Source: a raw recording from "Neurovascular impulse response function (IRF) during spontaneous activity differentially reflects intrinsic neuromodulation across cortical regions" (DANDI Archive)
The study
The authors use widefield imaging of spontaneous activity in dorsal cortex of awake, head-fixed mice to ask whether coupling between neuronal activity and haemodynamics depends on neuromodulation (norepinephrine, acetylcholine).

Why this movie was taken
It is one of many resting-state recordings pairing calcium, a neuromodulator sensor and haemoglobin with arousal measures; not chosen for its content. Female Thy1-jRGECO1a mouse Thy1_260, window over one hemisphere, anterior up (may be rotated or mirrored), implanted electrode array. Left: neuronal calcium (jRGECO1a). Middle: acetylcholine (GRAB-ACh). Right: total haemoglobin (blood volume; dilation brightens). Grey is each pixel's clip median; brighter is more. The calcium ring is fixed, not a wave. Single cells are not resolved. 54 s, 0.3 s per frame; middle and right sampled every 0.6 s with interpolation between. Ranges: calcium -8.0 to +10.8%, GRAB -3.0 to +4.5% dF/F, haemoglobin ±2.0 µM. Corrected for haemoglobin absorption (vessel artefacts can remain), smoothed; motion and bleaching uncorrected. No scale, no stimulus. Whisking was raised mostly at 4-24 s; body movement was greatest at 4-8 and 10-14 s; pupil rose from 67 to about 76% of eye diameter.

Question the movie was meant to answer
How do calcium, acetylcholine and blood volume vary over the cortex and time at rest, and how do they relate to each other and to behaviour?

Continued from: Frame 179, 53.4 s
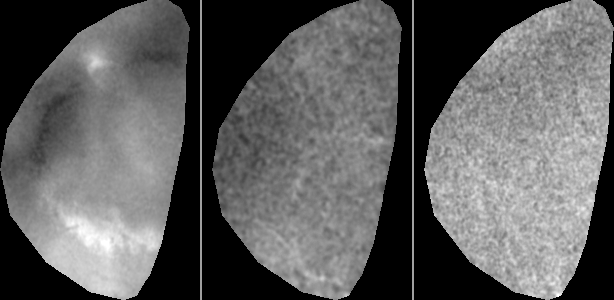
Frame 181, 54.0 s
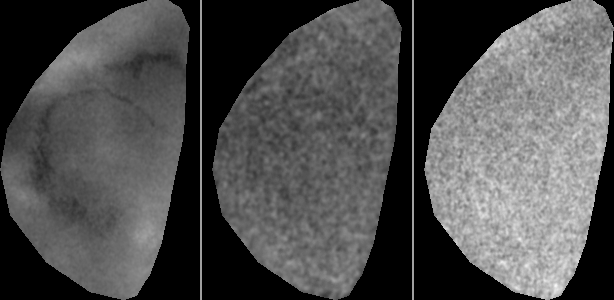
Cortex ends the clip closer to idling, with lower overall excitatory activity and acetylcholine but blood volume still modestly raised. The posterior burst of 53.4 s is over by 53.7 s, when posterior and lateral tissue is 2–3% below median. In Thy1 mice jRGECO1a loses half its signal in 0.11–0.18 s (PMC6181368), so a short burst followed by withdrawn synaptic drive fits, and the ring turns dark along with the tissue around it. At 54.0 s a smooth posteromedial patch appears beside the fading dark band, perhaps visual neurons becoming active, though one frame cannot establish it. A faint rise at the posterolateral edge lasts through 53.7 and 54.0 s, so local firing there is possible.

GRAB-ACh falls across central and medial cortex by 54.0 s, while posterior cortex remains slightly higher. Basal forebrain release may have waned, but such a quick fall alongside calcium keeps crosstalk likely.

Blood volume barely changes, staying fullest posteriorly, and the branching vessels remain faint. Vessels thus stay fuller as the other signals drop, but most of any response to the 53.4 s burst or the new patches would fall after the clip.

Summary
Excitatory neurons, basal forebrain acetylcholine axons and blood vessels interact here: local firing can dilate vessels, while arousal alters both firing and vascular tone. During whisking and movement, calcium rose across the window at 7–8.5 s and most strongly at 12.6–12.9 s. GRAB-ACh crested at 7.8, 12.6 and 24.0 s, strongest anteriorly or nearly so, while blood volume was low. Blood filled the window at 22.2 s and was below median by 23.4 s.

After the main whisking period, neurons fired in brief regional bursts: laterally (28.5, 30.6 and 35.7 s), then posteriorly (36.9–37.8, 42.9–45.0, 51.6 and 53.4 s), separated by quiet that was nearly global at 50.4 s. GRAB-ACh was mostly lower, and from about 36 s blood volume was higher. Posterior blood peaked about a second after posterior bursts, at 38.4–39.0 and 46.2 s, and drained after quiet at 40–42 s. Branching posterolateral vessels brightened and faded with it. The clip ended with low GRAB-ACh, modestly full vessels and a posteromedial calcium patch. The fixed ring and anterior lines exaggerated changes in nearby tissue; the bursts themselves extended well beyond them.

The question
Partly answered. Calcium varied regionally within 0.3 s; GRAB-ACh followed it at zero lag (r about 0.8 for the window averages), strongest anteriorly during arousal and posteriorly during later bursts. Coupling to blood differed with state. In the first 27 s, blood tended to fall after calcium rose (r about −0.5 at 1.2 s, window average); in the last 27 s, it rose after calcium (r about 0.7, and 0.8 posteriorly, at 1.2 s). Another clip of this mouse showed the same contrast between a still half and a whisking half. Arousal, acetylcholine, movement and constriction by unmeasured norepinephrine changed or may have changed together, so the cause is open. Lower late GRAB-ACh need not mean lower arousal: pupil stayed large, and bleaching is uncorrected. Crosstalk, motion and haemoglobin correction remain limits.

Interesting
1. The largest window-wide calcium rise (12.6–12.9 s) was not followed by filling, whereas the posterior burst at 37.5 s was followed by the largest filling. Arousal-linked constriction may override local dilation. Confidence is moderate for the contrast, low for the cause. Imaging norepinephrine and blocking its vascular receptors during whisking would test this.

2. GRAB-ACh rose locally over active posterior cortex (43.2–43.8 and 51.6 s). Basal forebrain axons may release acetylcholine regionally, or active cortex may promote release. Confidence is low, because jRGECO1a crosstalk could do the same. Recording a binding-dead sensor alongside jRGECO1a, then imaging cholinergic axons directly, would separate these.

3. Lateral and central-medial neurons sometimes changed together, both raised at 45.3 and 45.9 s and low at 46.5 s. They may belong to one network sharing thalamic or cortico-cortical drive. Confidence is low to moderate. Seed correlations over long, motion-corrected recordings, atlas registration and silencing one site would test this.

